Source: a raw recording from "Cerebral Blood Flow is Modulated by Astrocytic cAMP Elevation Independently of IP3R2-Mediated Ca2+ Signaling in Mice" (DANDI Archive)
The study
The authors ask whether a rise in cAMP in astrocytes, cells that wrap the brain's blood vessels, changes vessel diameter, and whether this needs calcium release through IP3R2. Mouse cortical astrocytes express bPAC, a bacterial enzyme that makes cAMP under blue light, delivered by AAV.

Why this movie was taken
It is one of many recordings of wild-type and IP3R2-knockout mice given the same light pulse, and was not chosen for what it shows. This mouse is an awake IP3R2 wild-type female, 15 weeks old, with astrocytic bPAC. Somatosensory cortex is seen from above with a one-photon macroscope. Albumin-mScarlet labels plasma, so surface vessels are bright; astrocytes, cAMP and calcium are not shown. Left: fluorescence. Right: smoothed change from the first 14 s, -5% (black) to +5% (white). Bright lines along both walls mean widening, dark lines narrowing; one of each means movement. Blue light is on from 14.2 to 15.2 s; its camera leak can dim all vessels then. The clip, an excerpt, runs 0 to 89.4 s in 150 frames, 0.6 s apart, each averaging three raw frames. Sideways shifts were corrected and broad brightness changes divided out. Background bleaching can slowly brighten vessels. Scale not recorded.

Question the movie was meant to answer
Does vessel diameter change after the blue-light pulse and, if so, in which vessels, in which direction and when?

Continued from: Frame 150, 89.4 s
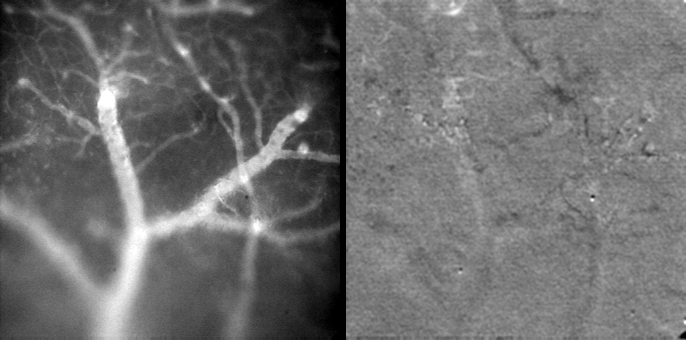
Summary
In this awake mouse's cortex, smooth muscle sets the calibre of a pial vessel that is probably an arteriole, while the larger, probably venous, trunk and branch should change mainly passively. Blue light should raise cAMP in astrocytes, which could signal to that muscle, though neither cAMP nor the signal is seen.

The arteriole was already active before light: its loop narrowed by about 11% near 7 s, then dilated to about 13% above average at 12.0 s and was easing back, still about 5% wide, when the light came. After the pulse at 14.2 to 15.2 s it constricted briefly (about 9% at 16.2 s), then dilated along a connected length by 18.6 s. Its loop averaged about 8% wide until 38 s and stayed mostly wide to about 44 s, with brief lapses to near pre-light width at 27.0, 28.8, 38.4, 40.2 and 42.6 s. Repeated short constrictions followed, notably at 46.8, 52.8, 54.6, 58.8, 64.8, 67.2, 75.0, 78.6 and 87.0 to 88.8 s. The upper venous trunk widened slowly, by about 4% at 35 to 39 s, and returned almost to its pre-light width by about 60 s. Other venous edges were mixed or one-sided, indicating movement, which probably also exaggerated the arteriole's fastest reversals.

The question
Partly. The presumed arteriole did change after the pulse: it dilated from about 18 to 44 s with brief lapses, best shown by both loop walls at 18.6, 30.0 and 37.2 s, then alternated between constriction and dilation (46.8, 48.0, 58.8, 75.0 s). In the last frame its loop was still about 7% narrow. The upper venous trunk widened slightly and gradually, with both walls moving outward; the large branch showed no convincing diameter change, and the dimming of both at 14.4 s was probably camera leak. The movie does not show that cAMP caused the dilation. A spontaneous dilation just as large peaked 2 s before light, so the post-light one stands out by its duration, not its size; a second recording from the same mouse, with the same pulse, shows no comparable sustained arteriolar dilation at that time. Blue light alone can dilate arterioles in mice without any light-sensitive protein, if strong enough (PMC5290324), and there is no light-only control here. One wild-type trial also cannot test the need for IP3R2.

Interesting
1. While the arteriole stayed wide, its fluctuations were smaller (about 2.5% scatter in width, against about 6% before light and 5% after 45 s); afterwards it constricted every 2 to 6 s or so. Astrocytic cAMP may have suppressed vasomotion, with oscillation returning as it faded; arousal could do the same. Confidence is moderate for the pattern, low for the cause. Repeat with light in bPAC-free mice, longer baselines, and pupil and running records.

2. The upper venous trunk widened and recovered smoothly over tens of seconds while the arteriole swung within seconds. Passive filling by extra arteriolar inflow would explain it, but the rise began just before the light and slow refocusing could mimic part of it. Confidence is moderate for the widening, low for the cause. Two-photon diameter and flow measurements in both vessels would test it.

3. The arteriole's parts narrowed together within a frame or so (58.8, 73.2 s), without a visible direction of spread, while a spot above the bend often brightened (7, 46.8, 58.8 s). Electrical coupling between wall cells could synchronise them; contraction may displace the vessel at the spot or change its plasma fraction. Confidence is moderate for the observations, low for the mechanisms. Fast line scans at several sites, two-photon stacks with labelled red cells, and gap-junction block could separate these.

